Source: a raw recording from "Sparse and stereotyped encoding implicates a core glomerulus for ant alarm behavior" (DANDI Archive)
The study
The authors image the antennal lobe, the brain's first smell centre, in living clonal raider ants (Ooceraea biroi) given alarm pheromones, general odorants or paraffin oil (negative control). They ask how alarm pheromones are represented across glomeruli and how alike this is between individuals.

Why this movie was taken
It belongs to the unilateral alarm pheromone set. A worker (98-104 days adult) expresses GCaMP6s in olfactory sensory neurons (ObirOrco-QF2, 15xQUAS-GCaMP6s); axons in a glomerulus brighten as calcium rises. The alarm pheromone 4-methyl-3-heptanol (12%) is given from 2.3 to 7.3 s. Right lobe, two-photon; up lateral, right anterior, though the picture may be rotated or mirrored. 40 volumes, about 1.2 s apart, 0-47.18 s; 0.385 µm per pixel. Left: fluorescence, dim planes brightened. Right: largest rise over the first two volumes (dF/F), black 0% or less to white +150%; falls are not shown. Both are maximum projections of 8 of 33 planes (35-140 µm deep), so depth is lost and activity between planes can be missed. Sideways movement was corrected plane by plane; depth drift, movement or bleaching may remain and cause speckle, patches or bright edges on the right.

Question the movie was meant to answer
Does calcium in the sensory axons change around the odour pulse, and if so where, when and for how long?

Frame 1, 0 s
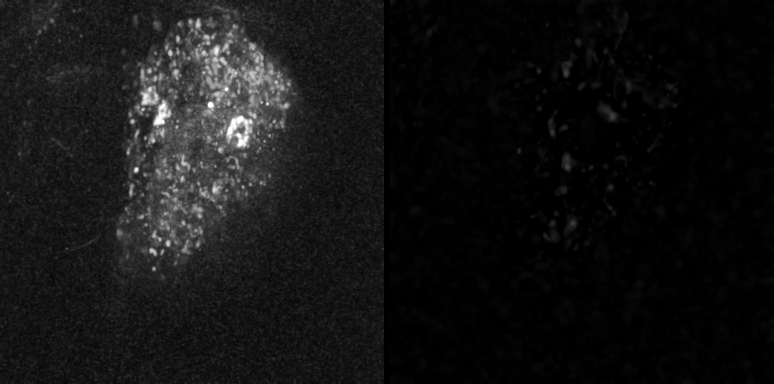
The antennal lobe is at rest, about two seconds before the odour arrives. Its input comes from olfactory sensory neurons in the antenna, each thought, as in other insects, to use mainly one odorant receptor paired with the co-receptor Orco. Neurons sharing a receptor send their axons to the same glomerulus, and this species has about 500 glomeruli. When an odorant opens the receptor channels, spikes travel to the axon terminals, calcium enters through voltage-gated channels, and transmitter is released onto projection neurons and local interneurons. GCaMP6s in these axons therefore reports the lobe's input, not its output.

The terminals fill a compact, grainy neuropil. One ring-shaped structure and a cluster along one edge are brightest, but resting brightness mixes sensor amount, axon density and resting calcium, so it does not mark them as active. The ring may be a glomerulus with axons concentrated in its rim. The change map shows only faint, scattered patches; because this volume helps set the baseline, these probably reflect noise, slight movement or small spontaneous fluctuations.

The test is whether 4-methyl-3-heptanol, an alarm signal, recruits a few dedicated glomeruli or many across the lobe, and how long their calcium stays raised.

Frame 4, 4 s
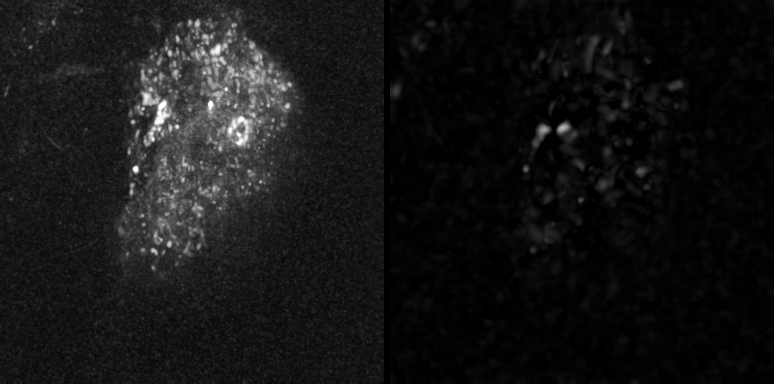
The antennal lobe may be starting to respond, but 1.3 s or so after odour onset the sensory axons show no rise that can be assigned to a glomerulus with confidence. The change map was nearly blank at 1 s and gained weak, widespread patches at about the time the odour valve opened. It now has two stronger spots beside and at the lower end of the bright edge cluster, which have jumped to roughly +90-100% within one volume.

Real input would look like this if a few receptor types detected 4-methyl-3-heptanol and their axons let in calcium while neighbours stayed quiet. Movement is at least as likely: the edge cluster has lengthened toward its lower end, exactly where one spot sits, the ring has begun to dim, streaks appear across the lobe, and faint rises extend beyond it. A slight shift of the brain in depth, perhaps as the ant moves, could do this. Calcium entry should hold in the same glomeruli while odour continues, then decay after 7.3 s; movement would put patches in changing places.

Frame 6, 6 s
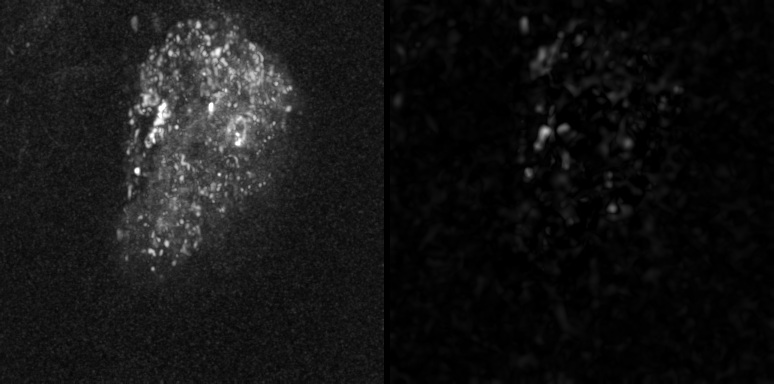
The antennal lobe still shows no broad calcium response, even though the odour has now been on for almost 4 s. At most, a few groups of sensory axons are carrying input. The two spots by the edge cluster have held their places since 4 s, the inner one fading to about +60% while the one at the cluster's lower end stays near +100%, as a sustained local calcium rise could. A third small spot, near the lobe's lower margin, reached about +80% at 5 s and is weaker at 6 s. Such sparseness would fit other work in this ant, where alarm pheromones activate only a few of about 500 glomeruli (PMC11265976).

Tissue movement remains the stronger explanation for most of the rest. The large ring has lost part of its rim and brightness, an arch-shaped structure below it, whole at 0 s and broken up at 1-4 s, has re-formed, and structures have emerged just outside the lobe, so the brain is probably shifting in depth. The upper edge patch grows in that setting.

My earlier test was too simple: a lasting shift can also hold patches in place, so decay after 7.3 s will be more telling.

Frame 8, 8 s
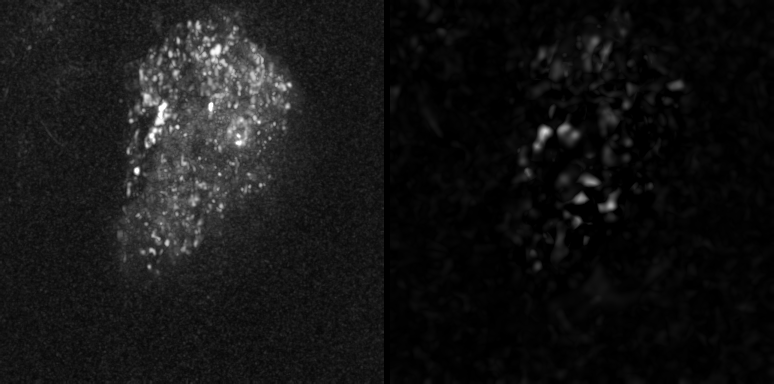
The sensory axons still give no lobe-wide calcium rise, but two small sites by the edge cluster have strengthened across the end of the odour pulse. The inner one has recovered from its dip at 6 s, so that fading was probably fluctuation rather than adaptation. Their fixed places make them the best candidates for glomeruli receiving real input, together with the spot near the lower margin, which has been up since 5 s apart from a dip at 6 s. Being still raised about 1 s after the pulse's nominal end does not yet count against them: GCaMP6s dims with a delay, and odour may linger around the antenna.

The other patches in the lower middle of the lobe rose only after 7 s. Late-recruited or odour-off input is possible, but movement is more likely: they are angular and match no clearly brightened glomeruli, while the neuropil there has lost its sharp grain and the structures just outside the lobe have vanished. The large ring has also dimmed by about a fifth since the valve opened. The change map hides such falls, which could mean a depth shift, bleaching or less calcium. The brain is probably shifting in depth again.

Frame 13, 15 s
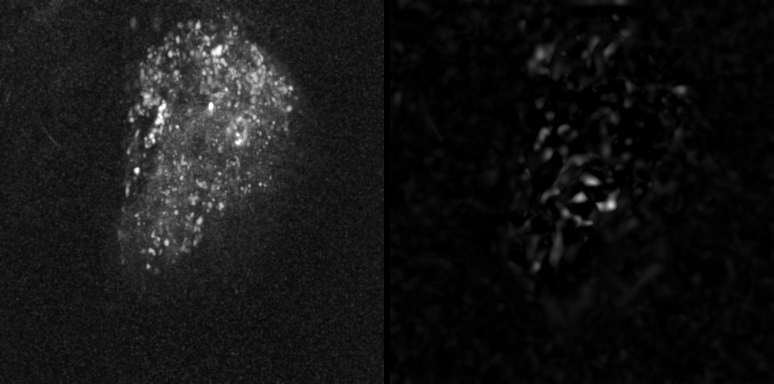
The two candidate sites by the edge cluster are losing signal, as sensory axons would when odour leaves the antenna and calcium is pumped out of their terminals. The site at the cluster's lower end was still near its peak of about +115% at 10 s, then weakened, and by 15 s both sites are down to about +50%. This fits a small, local odour response, but weakly: the inner site had already dropped sharply at 10 s and partly returned at 11 s, and the edge cluster itself now looks dimmer and more broken up, so a depth shift could also lower both.

The lower-middle patches now look even less like sensory input. Most disappeared by 10 s, then returned in almost the same angular shapes at 15 s, about 7 s after the pulse. The brain probably came back to a similar displaced position, although spontaneous activity cannot be excluded. The spot near the lower margin stayed raised throughout and is strongest at 15 s, without decay, which suggests a lasting shift more than a pulse-locked response. The lobe still shows no broad calcium rise.

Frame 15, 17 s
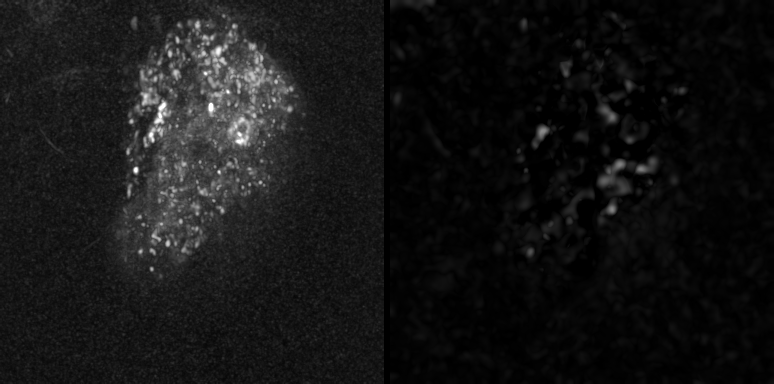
The sensory axons show no delayed, lobe-wide calcium rise nearly 10 s after the pulse; the lobe appears to be moving through another change of depth. The angular lower-middle patches weaken at 16 s, and by 17 s most are replaced by rounder ones nearer the large ring. The upper edge patch fades, and the ring regains a fuller rim that the change map traces faintly. Such a swap, with the lower margin turning hazy and faint structures appearing outside the lobe, is what a new optical section would produce. Spontaneous input to single glomeruli, such as a patch beside the ring that holds from 16 to 17 s, remains possible.

The site at the edge cluster's lower end brightens again at 17 s, so its fading by 15 s was not a simple decay as odour cleared. Lingering odour or spontaneous firing could revive it, but its return amid this shift weakens the case for a pulse-locked response.

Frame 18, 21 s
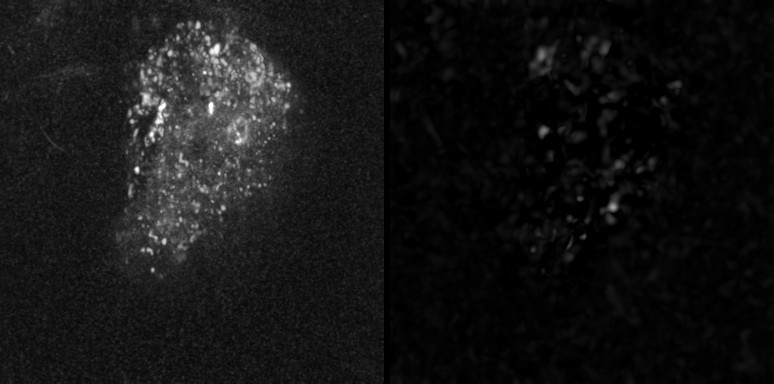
The sensory axons still show no broad or pulse-linked calcium rise, now about 13 s after the odour ended. The rounded patches below the large ring, and the patch beside it, largely collapse between 17 and 18 s, and the ring's faint trace disappears from the change map. In the same volume the angular lower-middle patches of 8 and 15 s come back, only to vanish again by 19 s. GCaMP6s itself can dim considerably within a 1.2 s volume, so speed alone does not decide, but one old pattern replacing another favours a depth shift over terminals clearing calcium. That weakens spontaneous input as the explanation for the patch beside the ring. The upper edge patch, faded at 17 s, returns by 19 s and strengthens at 21 s, as if an earlier optical section were coming back.

Two small sites keep their places throughout: one at the edge cluster's lower end, dimming at 19 s and more compact by 21 s, and one near the lobe's lower margin, which broadens at 18 s and then shrinks. Ongoing firing in a few receptor types could sustain them, but so could a lasting displacement; neither follows the pulse's timing.

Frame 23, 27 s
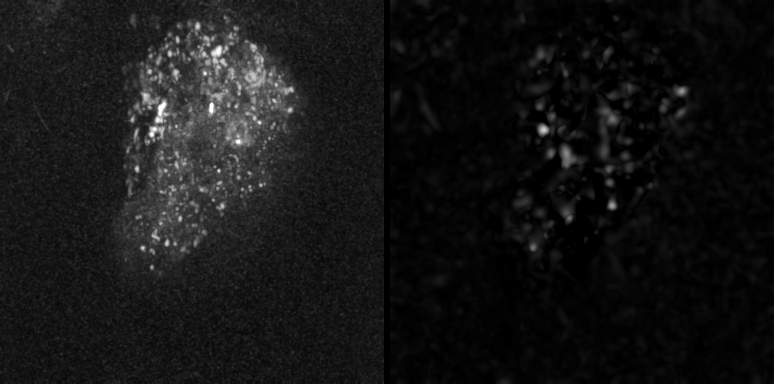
The sensory axons still show no calcium pattern that can be tied to the odour; the lobe seems to move back toward its starting depth and then away again. At 22 s the large ring is sharp and the change map is nearly blank. By 27 s the ring has blurred into a hazy patch with one bright point, while rises are scattered through much of the lobe, about 19 s after the pulse. Rises that grow as a landmark is lost suggest displacement rather than many receptor types firing late.

The site at the edge cluster's lower end dims by nearly half at 22 s and stretches into a thin streak, then is compact and bright again from 23 s; the lower-margin site almost disappears at 25 s and recovers. Steady firing, which I offered earlier, now looks less likely for both, since it should not dip when the tissue returns toward its starting place. A larger patch inward of the edge cluster appears at 25 s and strengthens by 27 s. Spontaneous input to one glomerulus could cause this, but so could the same shift.

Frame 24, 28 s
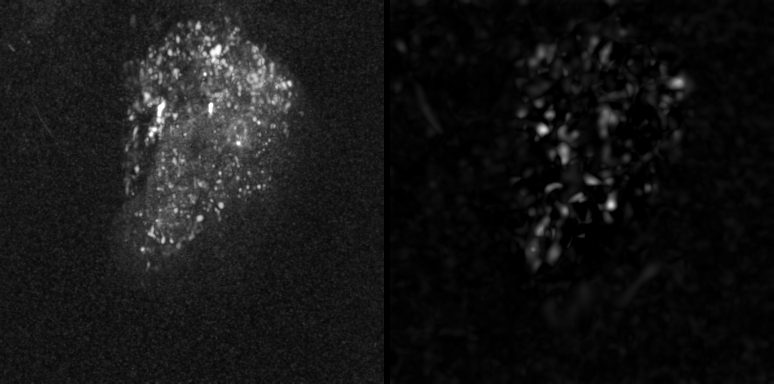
The sensory axons still show no lobe-wide calcium rise about 21 s after the odour ended, and the lower lobe again appears to be slipping through depth. Within a little over a second, crescents and angular patches appear across its lower middle, while the terminals at its lower tip rearrange into an arc and faint streaks show outside the neuropil. Firing in one receptor type should fill a rounded glomerulus; these thin shapes look more like terminals displaced from their baseline positions, much as at 8 and 15 s.

The site at the edge cluster's lower end holds its place with little change, while the lower-margin site brightens by nearly half, the upper edge patch grows, and so does a patch at the far edge of the lobe opposite the cluster. The patch inward of the edge cluster persists but narrows. Steady spontaneous input to these few glomeruli remains possible, but so many sites strengthening alongside the shift favours displacement, and none of it follows the pulse.

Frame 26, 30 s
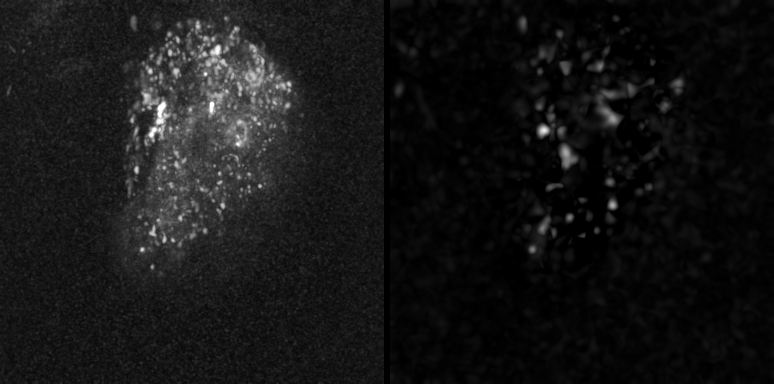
The sensory axons add no new lobe-wide calcium signal about 23 s after the odour ended; the lobe seems to be settling into yet another depth. The large ring's rim re-forms from haze while the arch below it, already present at 28 s, stays, and the ring is much dimmer than at the start, so this is probably a displaced section rather than a return to the starting one. Most crescents in the lower middle vanish or give way to small dots, and the upper edge patch, still strong at 29 s, fades within one volume. A wedge-shaped rise beside the large ring looks more like displaced neuropil than a filled glomerulus.

The site at the edge cluster's lower end stays bright, and the patch inward of it broadens again, while their surroundings change; the lower-margin spot also persists. That keeps steady spontaneous input to a few receptor types possible, slightly more than I allowed at 28 s. The dimming of the edge-cluster site at 22 s, when the large ring was sharp, still favours displacement, and no site follows the pulse.

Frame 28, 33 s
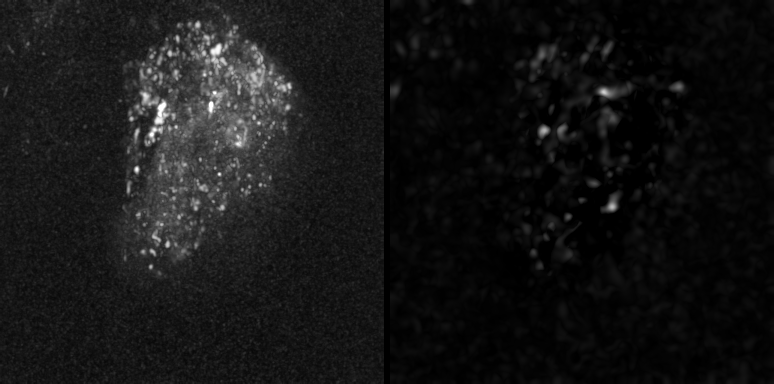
The sensory axons still show no odour-linked calcium rise about 25 s after the pulse, and the lobe appears to shift depth once more. The patch inward of the edge cluster holds through 31 s, then collapses to almost nothing by 33 s, just as the arch below the large ring breaks up and the terminals at the lower tip rearrange. Calcium clearance can be quick, but it would not redraw these landmarks, so the extra weight I gave at 30 s to spontaneous input there now looks misplaced.

The wedge beside the large ring breaks up by 31 s, leaving a small spot above it that lengthens into a bar. The lower-margin spot fades almost completely at 31 s and is back by 33 s, broader and more angular. These exchanges again look like terminals moving through the optical planes. The site at the edge cluster's lower end stays clearly raised in place, slightly dimmer, as does the patch at the lobe's opposite edge; steady firing remains possible there, but so does a lasting displacement.

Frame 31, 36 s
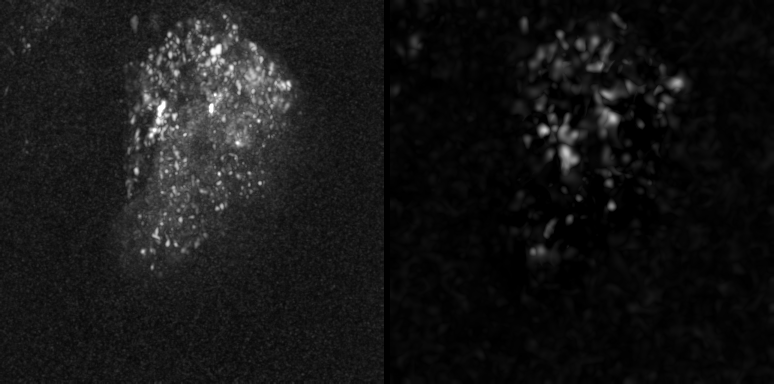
The sensory axons are probably not firing in a new burst here, about 29 s after the pulse; the lobe seems to flip between two positions. The patch inward of the edge cluster, probably the one lost by 33 s, returns at 34 s, nearly vanishes at 35 s and is back in almost the same shape, stronger, at 36 s. A central patch follows the same sequence, while the lower-margin spot fades at 34 s and returns at 35 s, staying on as a smaller point at 36 s. A faint structure outside the lobe also shows at 34 and 36 s but not at 35 s, which neuronal activity would not explain. Clearing and refilling in step with that structure points to displacement. The cause may be pumping of haemolymph or muscle contraction, but that is a guess.

The extra rises across the upper lobe at 36 s probably share this cause. My 30 s reading of "yet another depth" may instead have been part of such switching. The site at the edge cluster's lower end and the bar-like rise above the central patch persist in both states, so steady firing there remains possible, without any link to the odour.

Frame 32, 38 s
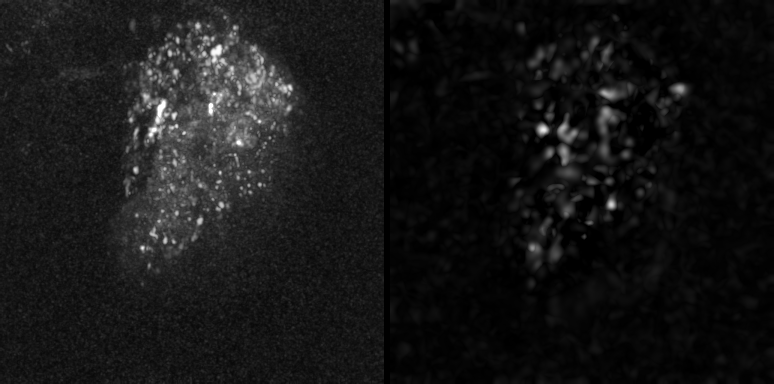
The sensory axons still show no odour-linked input about 30 s after the pulse, and the lobe is probably shifting position again. The patch inward of the edge cluster shrinks without vanishing, the central patch stretches into a dimmer column, and the upper-lobe rises weaken. At the same time, the lower lobe gains thin crescents and small patches, roughly doubling its total rise, while a faint streak appears outside the neuropil. A uniform fall in firing would not redraw shapes like this, and the crescents resemble those at 28 s, which I also took for displaced terminals.

Because the inward patch only partly fades, my two-position picture at 36 s was too simple: the lobe probably passes through intermediate positions, perhaps tilting or deforming so that its upper and lower parts move differently. The edge cluster's lower site stays in place and brightens by about a fifth, and the lower-margin spot by more than half. Steady firing in a few receptor types remains possible, but brightening that coincides with a shift does not establish it.

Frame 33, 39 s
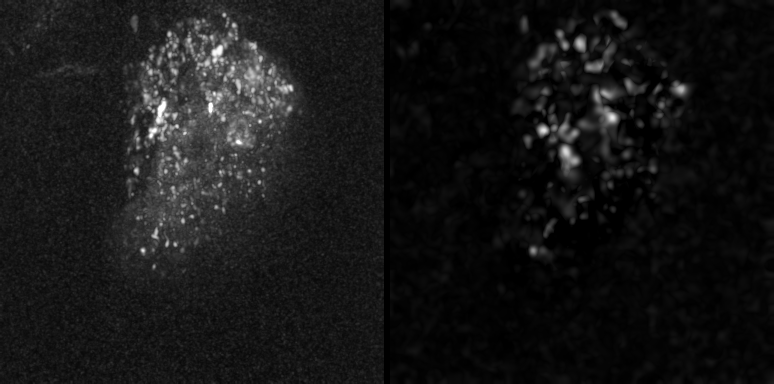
The sensory axons still show no odour-linked input about 31 s after the pulse; the lobe is probably tilting or deforming, with its upper and lower parts moving out of step. Rises strengthen across the upper lobe while most of those in the lower lobe fade, and the terminals at the lower tip thin out. A streak outside the neuropil also sharpens, which receptor firing would not explain. This opposite change reverses the pattern at 38 s and partly recalls 36 s, supporting tilt over a uniform depth shift.

The compact spot toward the lower margin, which I thought might reflect steady firing at 38 s, loses about four-fifths of its rise within one volume, as it did at 25 and 31 s, so steady firing now looks wrong. The central column condenses into a bright spot, and a patch below the U-shaped one inward of the edge cluster enlarges. New spontaneous input is possible at either, but both appear amid the shift. The edge cluster's lower site again stays in place.

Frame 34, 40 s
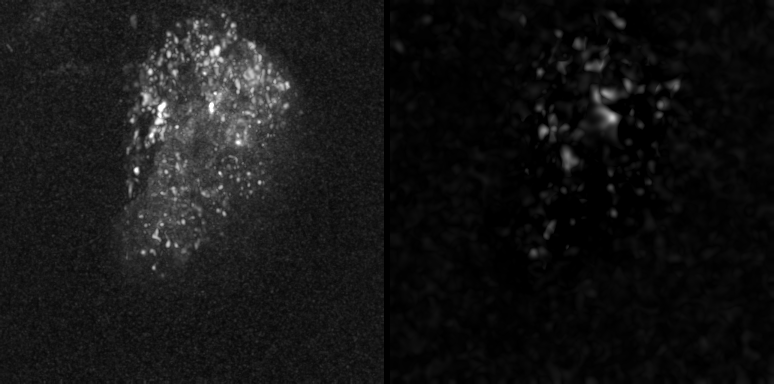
The sensory axons still show no odour-linked input about 33 s after the pulse, and the lobe is probably moving back from the position it held at 39 s. Rises weaken in both the upper and lower lobe, falling to about half overall, and the streak outside the neuropil fades. Meanwhile the arch below the large ring, reduced to a few dots at 39 s, becomes a continuous curve again. Calcium clearance alone would not redraw an arch while the rises around it fall.

The U-shaped patch inward of the edge cluster is largely lost and the one below it shrinks, so neither gains support as spontaneous input. The central spot instead nearly keeps its peak while its surroundings form a hazy wedge. One receptor type's terminals could be filling with calcium there, but the wedge's sharp, concave border and its near-disappearance at 35 s favour displaced neuropil. The edge cluster's lower site holds its place but dims by about two-fifths along with its surroundings, which slightly weakens the case for steady firing there.

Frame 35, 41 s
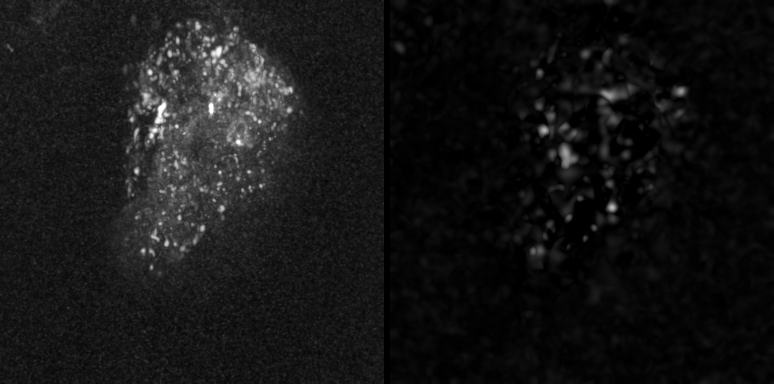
The sensory axons still show no odour-linked input about 34 s after the pulse, and the lobe has probably shifted position again. The central wedge loses more than half its rise within one volume, leaving a faint column with the brighter bar above it. GCaMP6s could dim almost that fast if a glomerulus stopped receiving spikes, so the speed does not settle it. Displacement still fits better, because the wedge becomes a column as it did at 38 s, and the spot near the lower margin reappears in the same volume, much as it did at 35 s when the wedge was last lost. The large ring and the arch below it both remain visible, so this is a small or local movement rather than a new section of the whole lobe.

The edge cluster's lower site and the patch inward and below it keep their places and brighten as the centre fades. This loosens the link I drew at 40 s between their dimming and that of their surroundings, so steady spontaneous input remains possible there, though a locally different shift could do the same.

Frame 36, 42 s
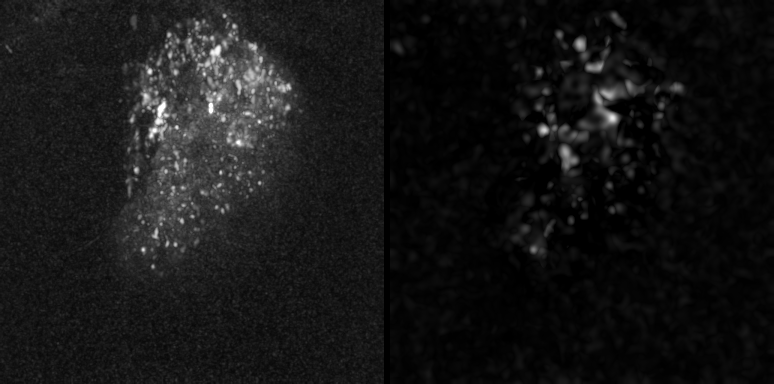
The sensory axons still show no odour-linked input about 35 s after the pulse; the lobe has probably swung back toward the position it held at 39-40 s. The central wedge returns within one volume, with its bright point and sharp concave border. A rise alone could be this quick, since GCaMP6s brightens faster than it dims, but the drop to under half at 41 s and return in a similar shape fit terminals moving out of the optical planes and back. Rises also reappear across the upper lobe while the lower lobe loses some of its own, and faint structures show outside the neuropil, again suggesting tilt or deformation.

The spot near the lower margin that reappeared at 41 s is lost again, so it was probably movement rather than firing. The edge cluster's lower site and the patch inward and below it barely change through this swing. Steady spontaneous input there remains possible, as does a lasting displacement that this swing does not disturb.

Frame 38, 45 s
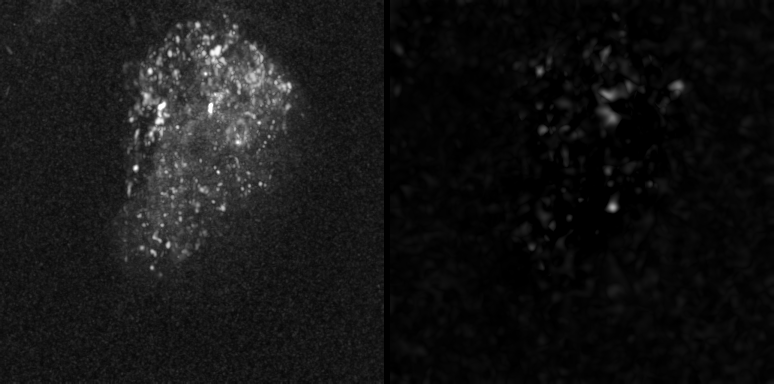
The sensory axons still show no odour-linked input about 37 s after the pulse; the lobe has probably moved part of the way back toward its starting depth. Rises weaken modestly by 44 s, then most collapse within one volume across both upper and lower lobe, while the large ring's outline clears from haze without regaining its brightness. Terminals clearing calcium would not sharpen the ring. The sparse map beside a clearer ring recalls 22 s, but the ring is dimmer than it was then and central rises persist, so the return is less complete.

The patch inward of and below the edge cluster largely fades, and the cluster's lower site loses more than half its rise, as both sites did less of at calmer moments. Calcium clearance could be this quick, but both fade together as the ring clears, and the edge-cluster site also dimmed at 22 s under similar conditions. The steady firing I kept possible at 42 s now looks unlikely at either; lasting displacement explains both better. The central wedge shrinks but survives. The compact spot near the lower margin brightens again, where a brief spontaneous input is possible, but it appears during the same shift and has come and gone before.

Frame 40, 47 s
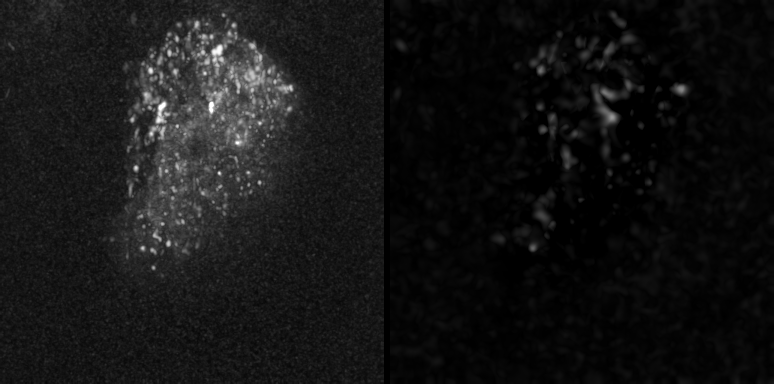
The sensory axons end the recording without a convincing odour-linked calcium rise, and the lobe probably shifts once more, about 40 s after the pulse. Little changes until 46 s. By 47 s rises return in the upper lobe and near the lower tip, while the large ring and the arch below it stay recognisable, so the movement is small or local. The patch inward of and below the edge cluster also partly returns, and the central wedge persists with the thin arms of the bar above it, which suits displaced neuropil better than one filling glomerulus.

The compact spot near the lower margin stays bright through 46 s, then vanishes within one volume, so the brief spontaneous input I allowed at 45 s now looks unlikely.

For the movie's question, any response was at most two small sites by the edge cluster at 4-10 s and perhaps the lower-margin spot from 5 s, never separable from movement. Receptors for 4-methyl-3-heptanol may still have driven a few glomeruli weakly or between these planes, so this is not proof of silence.

